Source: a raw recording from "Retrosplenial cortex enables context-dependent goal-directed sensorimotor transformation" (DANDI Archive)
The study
Thirsty head-fixed mice learn to lick for water within 1 s of a 3 ms single-whisker deflection, but only in one of two background noises, which alternate every 20 trials; licking after a tone is always rewarded. The authors ask how context changes the flow of cortical activity from sensation to movement.

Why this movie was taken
It is one of many sessions imaging the left dorsal cortex through the cleared skull, not chosen for its content. GCaMP6f in layer 2/3 excitatory neurons (line inferred; the file says GFP): brighter means more population calcium; single cells are unresolved. One dF/F panel, -2.2% (black) to +4.1% (white), each pixel's 25th percentile subtracted. Anterior right, lateral up, midline at bottom; top right corner is outside the brain and may flicker. Approximate positions (x from left, y from top, %): whisker S1 (36,42), whisker S2 (34,26), tongue/jaw S1 (61,41), tongue/jaw M1 (74,52), whisker M1/M2 (70,81), retrosplenial (43,90). 200 frames, 0-29.85 s, 0.15 s apart (15 raw frames averaged). Events: 2.9 s whisker deflection in brown noise (unrewarded), first lick ~3.2 s, no water; 15.7 s no-stimulus trial in pink noise (rewarded context) and 26.5 s no-stimulus trial, both without a lick response. Other movements are unlisted. Blood volume, motion and bleaching are uncorrected. Pixels 27.8 µm; image enlarged 2x.

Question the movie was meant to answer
Does dorsal cortical brightness change around the whisker deflection, licking and no-stimulus trials, where and when, and what changes occur at other times?

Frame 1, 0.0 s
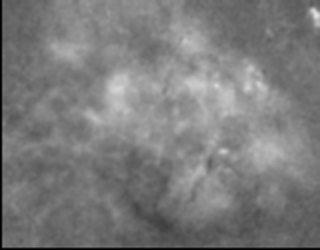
The cortex is awake and already patchily active 2.9 s before any scheduled stimulus. GCaMP6f reports summed calcium in layer 2/3 excitatory neurons, whose spikes and dendritic inputs let calcium enter and brighten the indicator; each patch pools thousands of cells and their neuropil. In mice generally, a deflected whisker drives brainstem and thalamus, then contralateral barrel cortex (whisker S1), with S2 and whisker motor cortex following within tens of milliseconds. Licking engages tongue and jaw sensory and motor areas. At 0.15 s per frame, much of that sequence will merge.

The experiment asks whether the background noise changes how far the same whisker input spreads toward movement. Here brown noise signals no reward, yet the mouse will lick.

For now, calcium is modestly raised at the lateral side of whisker S1 toward S2, around tongue/jaw S1 and in frontal cortex just beyond tongue/jaw M1, and weakly in whisker M1/M2. Cortex near retrosplenial is among the dimmest. This fits spontaneous sensorimotor activity, perhaps with whisking or small orofacial movements, but one frame cannot show whether it is rising or falling. The narrow dark and bright streaks follow vessels, so they probably reflect blood volume or motion rather than neuronal activity.

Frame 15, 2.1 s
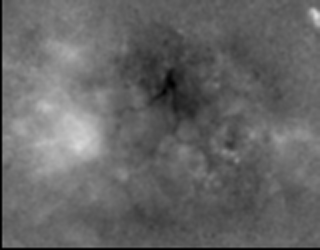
The cortex produced two brief orofacial surges in close succession, then partly quietened, all before the whisker deflection. Calcium began building in tongue/jaw S1 by 0.8 s and peaked there at 1.1 s, alongside a smaller patch between it and whisker S1. Both fell sharply at 1.4 s, returned almost fully at 1.5 s, and only then faded, so firing probably came in two short bouts. Unlisted jaw, tongue or face movements could explain them; whisker M1/M2 showed no comparable surge.

Cortex posterior to whisker S1, probably visual or parietal association areas, rose by 1.1 s too, was strongest at 1.5 s and is still raised, suggesting longer-lasting input, perhaps linked to arousal.

Tissue between whisker S1 and tongue/jaw S1 is now dark, most sharply along a branching vessel. Coming about 1 s after the first surge, this fits vessel dilation, with extra haemoglobin absorbing light; negative signals about 1 s after a stimulus also occur with a calcium-insensitive reporter [PMC8285666]. The coming whisker input therefore meets an uneven, already changing baseline.

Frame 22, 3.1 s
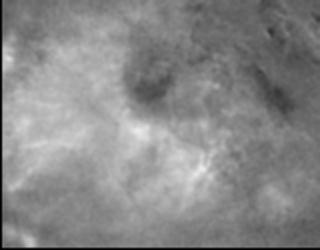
The whisker deflection is now driving barrel cortex, on top of activity that had already reorganised by itself. At 2.2-2.4 s the anterolateral part of whisker S1 flared with no scheduled stimulus, perhaps from whisking or self-contact. By 2.7 s it had faded, while a band medial to S1 and medial sensorimotor cortex, probably limb-related, became active.

At 3.0 s, just after deflection, calcium jumps by about 1.7% in and just medial to whisker S1, with a weaker rise around S2, as expected from thalamic input; a GFP mouse deflected under the same microscope shows no such jump. By 3.1 s the rise covers posterior and medial sensorimotor cortex, and tongue/jaw S1 recovers from its dip, just before the first lick. Whisker M1/M2 rises only modestly. Sensory spread and lick preparation cannot be separated here, and the sharpened vessels and edges suggest brain motion adds to the signal.

The dark domain between whisker S1 and tongue/jaw S1 had lightened by 2.4 s, then became rounded and darker by 2.9 s, before the deflection. Its partial refilling at 3.1 s coincides with the brain shift, so returning activity, blood and motion cannot be told apart there.

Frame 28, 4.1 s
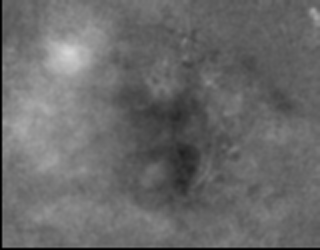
The cortex moves from a broad response to the deflection into a lick-period pattern, then quietens. Around the first lick, at 3.3 s, calcium rises in tongue/jaw S1, as expected from tongue and jaw feedback, though the motor command may contribute. The larger rise is medial: sensorimotor activity narrows by 3.5 s to one focus, probably trunk or limb cortex, at nearly 3% above baseline, suggesting a body movement with the lick. By 3.8 s the strongest orofacial signal lies farther forward, toward tongue/jaw M1, before fading. Whisker S1 fades over the same period, and whisker M1/M2 shows no distinct peak.

A separate patch posterior to S2, probably auditory cortex, flares at 3.8 s and persists, too late for direct whisker input. It also rose before the trial, so lick sounds, a missed reward or spontaneous activity could each explain it.

From 3.8 s, medial S1 and neighbouring limb cortex darken below their surroundings, about 1 s after the deflection. Increased blood volume fits that delay. A GFP mouse darkens just as patchily within about 1 s of its first lick, so reduced firing is possible but not required.

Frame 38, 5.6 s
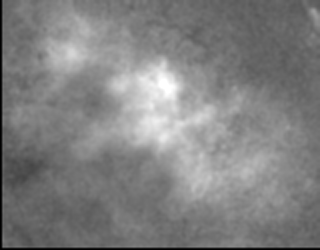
Sensorimotor cortex goes from a post-lick trough into a new, unscheduled surge. Tongue/jaw S1 is darkest at 4.3 s, about 1 s after its lick-period rise, and stays dark until about 4.8 s, a delay that fits added haemoglobin from increased blood flow; reduced firing may add to it.

Recovery begins posteriorly: a small anterior whisker S1 focus flickers at 4.5 s, then a band medial and posterior to whisker S1 rises at 4.8 s. By 5.1 s, anterior whisker S1 fills in while frontal cortex near whisker M1/M2 rises too. This pairing suggests self-generated whisking, with touch or movement feedback. At 5.6 s, the posterior band has weakened, and calcium peaks between whisker and tongue/jaw S1, probably snout and forelimb cortex, with motor areas joining. A whole-face or body movement could explain this, as could arousal.

The patch posterior to S2 fluctuates, peaking at 5.1 s, so a single delayed response to the trial now seems unlikely.

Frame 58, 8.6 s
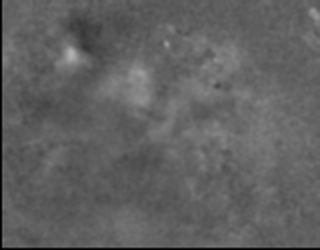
The surge spreads across most of sensorimotor cortex, then collapses into separate local activity with no scheduled event. At 5.9-6.0 s calcium peaks between whisker and tongue/jaw S1, probably snout and forelimb cortex, and frontal motor areas join, as expected for a broad movement or arousal burst. Most of it is gone by 6.6 s, so firing probably fell abruptly. Tongue/jaw S1 then flashes twice: at 6.9 s, almost as bright as in the surge and gone a frame later, and at 7.4 s, before activity passes to forelimb cortex at 7.5 s. Short jaw or tongue movements could drive these.

The patch posterior to S2 has its longest flare yet, at 7.0-7.7 s and about as bright as at 5.1 s, while neighbouring whisker S1 is dark. This compact, separately timed activity suggests local auditory input rather than whole-body movement.

Whisker S1's dip, about 1 s after the surge, and the dark rim lateral and anterior to the flare at 8.6 s fit delayed blood-volume rises, perhaps with less firing. By 8.6 s only anterior whisker S1 and the weakened patch stand out.

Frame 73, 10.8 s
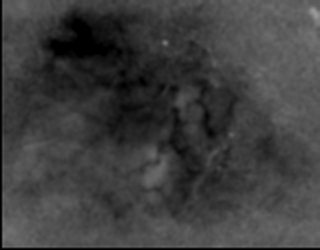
A sudden unscheduled movement probably drives a sensorimotor burst, and a large blood-volume response then overtakes it. Beforehand, activity moves from anterior whisker S1 to a small focus between whisker and tongue/jaw S1 at 9.0-9.3 s, while the patch posterior to S2 fades. Medial limb or trunk cortex begins to lighten at 9.5 s, and at 9.6 s calcium rises abruptly there and in tongue/jaw S1 together. Ripples and bright vessel edges show that the brain also shifted, as it did at the lick, so the cortex-wide brightening is partly motion. Tongue/jaw S1 is strongest at 10.1 s, when the face may be most engaged. By 10.5 s it has faded, and the limb or trunk focus has re-formed as a compact spot with a second small brain shift, so the body may have moved again.

Darkening starts posterior to S2 by 10.2 s, only 0.6 s after the burst began, and covers much of sensorimotor cortex by 10.8 s, outlining branching vessels around tongue/jaw S1. This fits dilating arteries, perhaps middle cerebral branches, whose haemoglobin absorbs light. The surviving limb focus is therefore probably dimmed by blood as well as by falling calcium.

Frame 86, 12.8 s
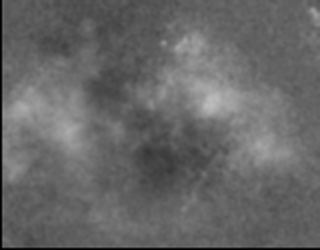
A large blood-volume response overtakes sensorimotor cortex, clears, and gives way to a new unscheduled calcium sequence. Darkness spreads outward from the branching vessels, engulfs tongue/jaw S1 and the limb or trunk focus, and is deepest at 11.3 s, about 1.7 s after the burst began. This delay and the vessel-first spread strongly support arterial dilation; a GFP mouse develops the same branching, clipped darkness after licking, so falling calcium need not contribute. The dark cortex is clipped at the display minimum, so calcium there cannot be judged.

Most tissue lightens gradually from 11.7 s, as blood clearance could explain. Cortex between whisker and tongue/jaw S1, probably snout, recovers much faster: it rises at 12.2 s and becomes a strong, compact patch at 12.4 s, so renewed firing is likely there. By 12.8 s it has faded, while tongue/jaw S1, a spot lateral to it, frontal cortex beyond tongue/jaw M1 and posterior visual or parietal cortex are raised. This order suggests a snout movement followed by jaw or tongue movement, but a travelling spontaneous wave is possible. Limb cortex stays dim, so whole-body movement seems less likely.

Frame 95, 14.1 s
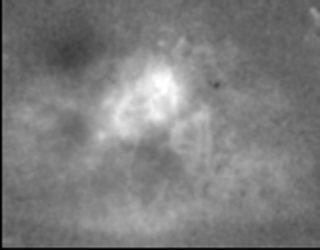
Face cortex passes activity from its orofacial to its whisker part, in the reverse order to the last sequence and again with no scheduled event. Cortex near retrosplenial flares briefly at 13.2 s as the posterior patch fades and limb cortex partly refills. By 13.5 s calcium peaks in tongue/jaw S1, with frontal cortex beyond tongue/jaw M1 raised; snout cortex and whisker S1 join by 13.7-13.8 s. By 14.1 s snout cortex and anterior whisker S1 are strongest, while tongue/jaw S1 has returned near baseline.

A jaw or tongue movement leading into whisking or snout movement could explain this, and rippled vessel edges near limb cortex at 14.1 s suggest that the brain shifted. The reversed order weakens a fixed-direction wave, though spontaneous spread between neighbouring face maps remains possible.

Cortex posterior to S2 darkens from 13.7 s without a preceding local flare, so reduced firing is plausible, although blood volume could contribute.

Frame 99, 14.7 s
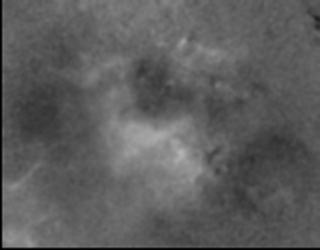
The face-cortex activity moves medially into limb cortex and then dies down, still with no scheduled event. At 14.3 s the lateral snout peak has fallen while whisker S1 stays strong and calcium jumps in probable forelimb cortex medial to tongue/jaw S1. By 14.4 s these regions join into a continuous band that has shifted medially, and by 14.7 s only weak activity remains in the band and adjoining limb cortex. Such an orderly shift gives more weight to a travelling wave than my last note did, but whisking followed by a forelimb or body movement could also recruit these maps in turn.

Snout cortex drops below its surroundings by 14.6 s, roughly 0.8 s after it joined the sequence, so reduced firing and early blood inflow probably combine. Frontal cortex around and beyond tongue/jaw M1 darkens at 14.7 s, about 1 s after its own rise, which also fits blood. Posterior cortex dims from 14.4 s without a strong local flare, so reduced firing is at least as plausible there.

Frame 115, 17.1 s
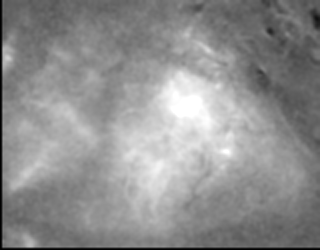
The no-stimulus trial at 15.7 s evokes no clear immediate response, as expected without whisker input, but a face burst and then a cortex-wide surge follow. Beforehand, a small tongue/jaw S1 focus flickers at 15.0-15.3 s while medial whisker S1 and, more strongly, motor cortex beside forelimb cortex darken. The latter centres on a branching vessel about 1 s after the limb band peaked, which fits arterial dilation, perhaps with less firing.

Snout cortex is already faintly raised at 15.6 s, before the trial, and jumps at 16.1 s while a broad posterior region, probably visual or parietal cortex, dips until 16.2 s. By 16.4 s snout cortex and tongue/jaw S1 are bright together, then fade by 16.7 s, suggesting a small face movement without licking. At 17.0 s, just after the 1 s response window, a compact tongue/jaw S1 focus flares before most of the skull-edge displacement, so real calcium entry began it. At 17.1 s the focus saturates the display while limb, motor and posterior cortex rise too, and a late lick or body movement is possible. Shifted vessel and skull-edge outlines show that brain motion inflates the broad rise.

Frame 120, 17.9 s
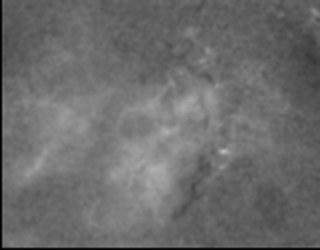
The surge after the no-stimulus trial moves from orofacial to limb or trunk cortex and then collapses. At 17.2 s tongue/jaw S1 is still saturated as the medial limb or trunk focus reaches its own peak, about 0.15 s after the orofacial one. This suggests a face movement that grows into a body movement, though arousal could recruit both. A late limb peak also ended the 9.6-10.5 s burst, but there limb cortex had risen with the face from the start. The displaced skull-edge outlines largely fade by 17.4 s, while the sensorimotor rise lasts until 17.7 s, so more of it was real calcium than motion.

By 17.6 s the orofacial signal has split, and its anterior part outlasts the original peak, perhaps because neighbouring tongue, jaw or forelimb maps are engaged in turn.

At 17.9 s both foci drop within one frame. Reduced firing probably contributes, but the branching vessel beside limb cortex has darkened steadily since 17.4 s, and a dark oval lies at the anteromedial edge of whisker S1. An early blood-volume rise therefore probably deepens the fall, with renewed brain shift possible.

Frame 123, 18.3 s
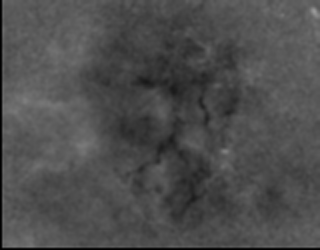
Blood flow is now overtaking the fading calcium surge, as it did after the 9.6 s burst. Tongue/jaw S1 is still raised at 18.0 s, while limb or trunk cortex is already dimming; by 18.1 s most of the orofacial peak is gone. Reduced firing would let calcium fall, but GCaMP6f is unlikely to lose that much signal in 0.15 s, so haemoglobin absorption probably hastens the drop.

Separate vessel segments darken first, beside tongue/jaw S1 and limb cortex. By 18.3 s they join a branching tree that reaches around the limb focus, about 1.1 s after the surge peaked, which fits dilating arteries. Tissue between branches, including the remnant limb focus, stays lighter, perhaps because capillaries fill later.

Lateral cortex darkens too although it was not a centre of the surge, so the response probably follows arterial territory as well as local activity. Posterior cortex is largely spared, which argues against a uniform brain shift or focus change.

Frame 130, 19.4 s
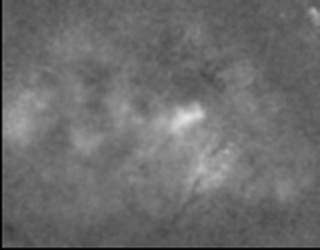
Blood-volume darkening peaks across sensorimotor cortex and then gives way to a new, unscheduled calcium rise. Arterial branches sharpen at 18.5 s; by 18.6 s, about 1.4 s after the surge, the surrounding tissue has darkened too, as expected if dilation spreads into smaller vessels. Posterior cortex joins within 0.3 s, so the sparing I noted was only a delay; such a fast drop may also include reduced firing.

By 18.9 s limb cortex is lightening, while tongue/jaw S1, the surge's strongest site, stays darkest. At 19.1 s a band appears at its medial edge, probably forelimb cortex, and becomes a compact focus by 19.4 s. Motor cortex between tongue/jaw M1 and whisker M1/M2 rises with it, suggesting a forelimb movement, though none is recorded. Far-posterior, probably visual, cortex follows at 19.2 s, perhaps through arousal. This recovery is too fast for blood clearance alone, so renewed firing probably drives much of it.

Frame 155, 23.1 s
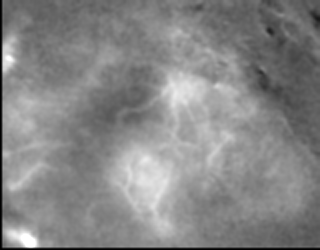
Self-generated sensorimotor activity moves through the face maps, a blood-volume trough follows, and another orofacial-limb burst with brain motion starts, none of it scheduled. The forelimb focus gives way by 20.0 s to snout, lateral orofacial and frontal cortex, which peak at 20.1-20.4 s. Whisker S1 peaks at 20.6 s, followed by its anteromedial edge together with tongue/jaw S1 at 21.3 s. The strongest event is at 21.8 s, when snout cortex and neighbouring tongue/jaw S1 flash, reach the display maximum and fade within about 0.3 s. Whisking that grows into broader face movement could explain this sequence.

Frontal and anterolateral cortex darken by 21.9 s, over 1 s after their rise, and most sensorimotor cortex follows by 22.5 s. This fits delayed haemoglobin absorption, perhaps with reduced firing.

Tongue/jaw S1 lightens first, at 22.8 s; by 23.1 s it and medial limb or trunk cortex are bright together, as at 9.6 and 17.1 s, while whisker S1 stays comparatively dark. Bright vessels and skull edges mean brain motion inflates this, probably from a vigorous movement. The recurrence makes my suggested link between the 17.1 s surge and the no-stimulus trial less likely.

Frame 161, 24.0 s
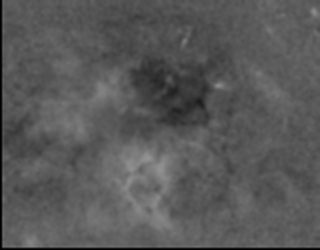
The burst with brain motion peaks in orofacial and limb cortex together, adds a late whisker-related focus, and collapses with no scheduled event. Tongue/jaw S1 is still as bright at 23.4 s as at 23.1 s when medial limb or trunk cortex reaches its maximum, and activity spreads forward toward motor cortex. The face led only at onset, by about 0.15 s, so a face movement growing into a body movement is possible but not strongly shown, and skull-edge brightening means motion inflates the 23.4 s peak.

By 23.6 s those edges have faded, yet calcium rises posteriorly and at the whisker S1 border toward S2. The border focus becomes compact at 23.7 s, when limb cortex is fading, so it is probably real activity, perhaps from whisking or touch.

At 24.0 s tongue/jaw S1 and snout cortex darken abruptly, 0.6-0.9 s after the orofacial plateau. That delay fits incoming blood, but the rapid drop suggests falling calcium contributes. Limb cortex is also fading at its centre, while its outlining vessels stay bright, perhaps from residual brain displacement.

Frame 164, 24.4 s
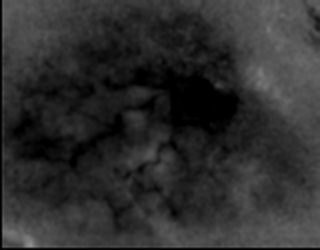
A third large blood-volume response now overtakes the burst, starting where activity was strongest and then following the arterial tree. Tongue/jaw S1 and adjoining snout cortex deepen first, at 24.1 s. By 24.3 s much of this territory is clipped at the display minimum, and by 24.4 s the clipped zone has grown forward toward tongue/jaw M1, so calcium there cannot be judged.

Branches running posteriorly past whisker S1 darken and appear to widen from 24.1 to 24.4 s, about 1-1.3 s after the orofacial and limb peaks, as expected for dilating arteries. Lateral and posterior cortex dims between them, probably through smaller vessels and reduced firing. Frontal cortex near whisker M1/M2 and the midline dim less, which argues against a uniform brightness loss.

Around limb cortex, most bright vessel outlines give way to dark segments by 24.3 s, consistent with fading displacement and incoming blood. A small patch on its lateral side stays raised at 24.3 s, then weakens, probably leftover calcium still visible between branches.

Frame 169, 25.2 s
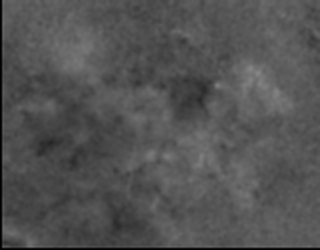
The blood-volume response clears within about 0.8 s, while limb or trunk cortex and other sites become active, with no scheduled event. At 24.6 s the clipped territory around tongue/jaw S1 breaks up. By 24.9 s most surrounding tissue has lightened, but one vessel segment stays dark, as expected if that artery remains dilated after haemoglobin has fallen elsewhere. Whisker and snout cortex regain about 1.5-1.7% in this time, a pace that clearing blood alone also reaches in a GFP mouse, so returning firing is possible but not shown by speed.

Limb or trunk cortex brightens to a compact peak at 24.8 s, dips, and peaks again at 25.1 s before fading. Its paired spots flank a branch that was dark earlier, so they are probably one active domain shadowed by a vessel. This renewed rise corrects my view that the patch was only leftover calcium.

A bright streak at 24.8 s lies just beyond the frontolateral brain edge, so it probably reflects displacement of overlying tissue rather than cortical firing. A weak rise runs along the whisker S1–S2 border at 24.8-24.9 s, and the probable auditory patch posterior to S2 begins another flare by 25.1-25.2 s.

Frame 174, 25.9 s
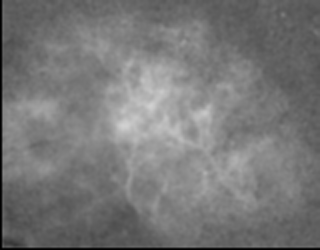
A new unscheduled burst now builds in whisker and snout cortex, 0.6 s before the next no-stimulus trial, so that trial cannot have caused it. The limb or trunk focus brightens once more at 25.4 s and fades. Calcium then rises in probable forelimb cortex medial to tongue/jaw S1 at 25.6 s, jumps at the anteromedial edge of whisker S1 at 25.8 s, and spreads laterally into snout cortex by 25.9 s. This limb-to-face order reverses that of 14.1-14.7 s and of the 17.1 s burst, so no single direction is fixed. A forelimb or body movement leading into whisking could explain it, as could spontaneous spread.

Motor cortex between tongue/jaw M1 and whisker M1/M2 joins last, while tongue/jaw S1 only recovers from its trough. The probable auditory patch posterior to S2 peaks separately at 25.5 s.

Vessels that were dark at 24.4 s are now bright. With little skull-edge brightening, this may be arteries narrowing after dilation; vessel-shaped brightening attributed to constriction is also seen with calcium-insensitive GFP [PMC12119086]. Brain motion could contribute.

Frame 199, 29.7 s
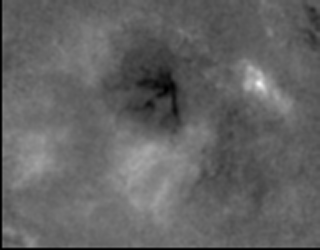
The second no-stimulus trial, at 26.5 s, evokes no distinct response: whisker S1 does not jump at 26.6 s, and activity has already moved to tongue/jaw S1, lateral cortex and motor cortex medial to tongue/jaw M1. Lateral, probably auditory, cortex rises slightly at 26.6 and 27.0 s, like its earlier unscheduled flares. A large orofacial burst then builds. Calcium concentrates in tongue/jaw S1 at 27.2 s, shifts to probable forelimb and snout cortex at 27.9 s while posterior cortex darkens, and saturates the display in and lateral to tongue/jaw S1 from 28.2 s, most widely at 28.4 s, as posterior cortex recovers. A face movement could drive this, but no lick is recorded and the skull edges barely shift, unlike at 9.6, 17.1 and 23.1 s. Limb cortex shows no sharp peak, so face bursts need not recruit it.

By 29.1 s only small foci survive. At 29.7 s, about 1.3 s after the peak, vessels beside tongue/jaw S1 and in snout cortex are almost black, again fitting arterial dilation, perhaps with reduced firing. Limb cortex stays modestly raised. The bright streak just beyond the frontolateral brain edge is probably displaced overlying tissue, not firing cortex.

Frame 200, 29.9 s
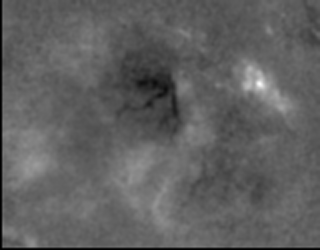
The blood-volume response spreads along its arterial branches as the movie ends, while calcium in limb cortex wanes. The thin branch running back to the anteromedial edge of whisker S1 is now sharper, and tissue medial to it has dimmed, as expected if dilation moves into smaller vessels about 1.5 s after the burst peaked. Limb cortex loses brightness next to this territory, so falling calcium and incoming haemoglobin probably combine. Just anterior to the main vessel, tongue/jaw S1 lightens slightly, perhaps early renewed firing, though one frame cannot establish that.

The frontolateral streak persists just outside the brain edge, so it says nothing about frontal firing; residual displacement of the overlying tissue is the likelier cause.

Overall, one deflection was followed by a whisker S1 rise and then lick-period orofacial and limb activity, and neither no-stimulus trial evoked a distinct immediate response. The largest changes were unscheduled bursts, some with brain motion like that at the lick and so probably movement-related, followed by blood-volume troughs. With one stimulus in one context, this clip cannot show context dependence.

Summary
Layer 2/3 excitatory neurons let calcium in when they fire, which brightens GCaMP6f. Active tissue also recruits blood, whose haemoglobin then dims the same pixels. Both processes shaped this movie, along with some brain motion. Spontaneous activity came first, including a double tongue/jaw S1 surge at 1.1 and 1.5 s. After the 2.9 s deflection, whisker S1 rose at 3.0 s, sensorimotor cortex by 3.1 s, and limb and tongue/jaw cortex through the lick period (3.3-3.8 s). A trough followed, then an unscheduled surge peaking near 6.0 s.

Further bursts began near 9.6, 17.0 and 22.8 s, each involving tongue/jaw and limb or trunk cortex. They were not all larger than the early surges, but each carried the skull-edge shift seen at the lick, so movement probably accompanied them. Snout cortex flashed at 21.8 s, and a burst at 28.4 s saturated orofacial cortex with neither a limb peak nor a clear brain shift. Darkening followed the bursts at 9.6, 17.0, 22.8 and 28.4 s along arterial branches, deepest about 1-2 s later. A GFP mouse shows the same pattern after licking, so dilation suffices and reduced firing is only possible. Between bursts, whisker, snout and forelimb maps became active in varying orders.

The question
Partly answered. Brightness rose by about 1.7% in and medial to whisker S1 at 3.0 s, unlike in a GFP mouse, and spread across sensorimotor cortex by 3.1 s. It then favoured limb and tongue/jaw S1 (3.3-3.5 s) and cortex toward tongue/jaw M1 (3.8 s). Whisker M1/M2 rose only modestly. One trial against an active background, with a lick 0.3 s after deflection, cannot separate sensation, lick preparation and movement. No distinct immediate response followed the no-stimulus trials (15.9 and 26.6 s). The surge from 17.0 s came 1.3 s after the first, but similar bursts at 9.6 and 22.8 s make a causal link doubtful. Unscheduled changes were larger, as the 17.1 and 24.4 s frames show. Context dependence cannot be tested here.

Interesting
1. Bursts at 9.6, 17.0 and 22.8 s paired orofacial with limb or trunk cortex and brain motion. The face clearly led only at 17.0 s; at 22.8 s it led by one frame, and at 9.6 s both rose together before a late limb peak. One movement programme or arousal may recruit both maps. The pairing is clear, the order and cause uncertain. Face and body video with pupil tracking, over many bursts, would test this.

2. Tongue/jaw and snout cortex darkened vessel-first after bursts. Refilling at 24.4-25.2 s was no faster than in a GFP mouse, whereas forelimb cortex at 19.1-19.4 s and snout cortex at 12.2-12.4 s recovered faster than blood did there, so firing probably returned. Simultaneous haemoglobin reflectance, with electrode recordings, would separate the two in one animal.

3. A patch posterior to S2 flared at 0.3, 3.8, 5.1 and 7.0-7.7 s, with weaker rises slightly more laterally at about 25.5 and 27.0 s, often out of step with neighbouring whisker S1. It lies near the approximate atlas position of auditory cortex and may respond to self-made or background sounds. Its separate timing is moderately secure, its trigger a guess. Tone mapping and sound recording could test it.

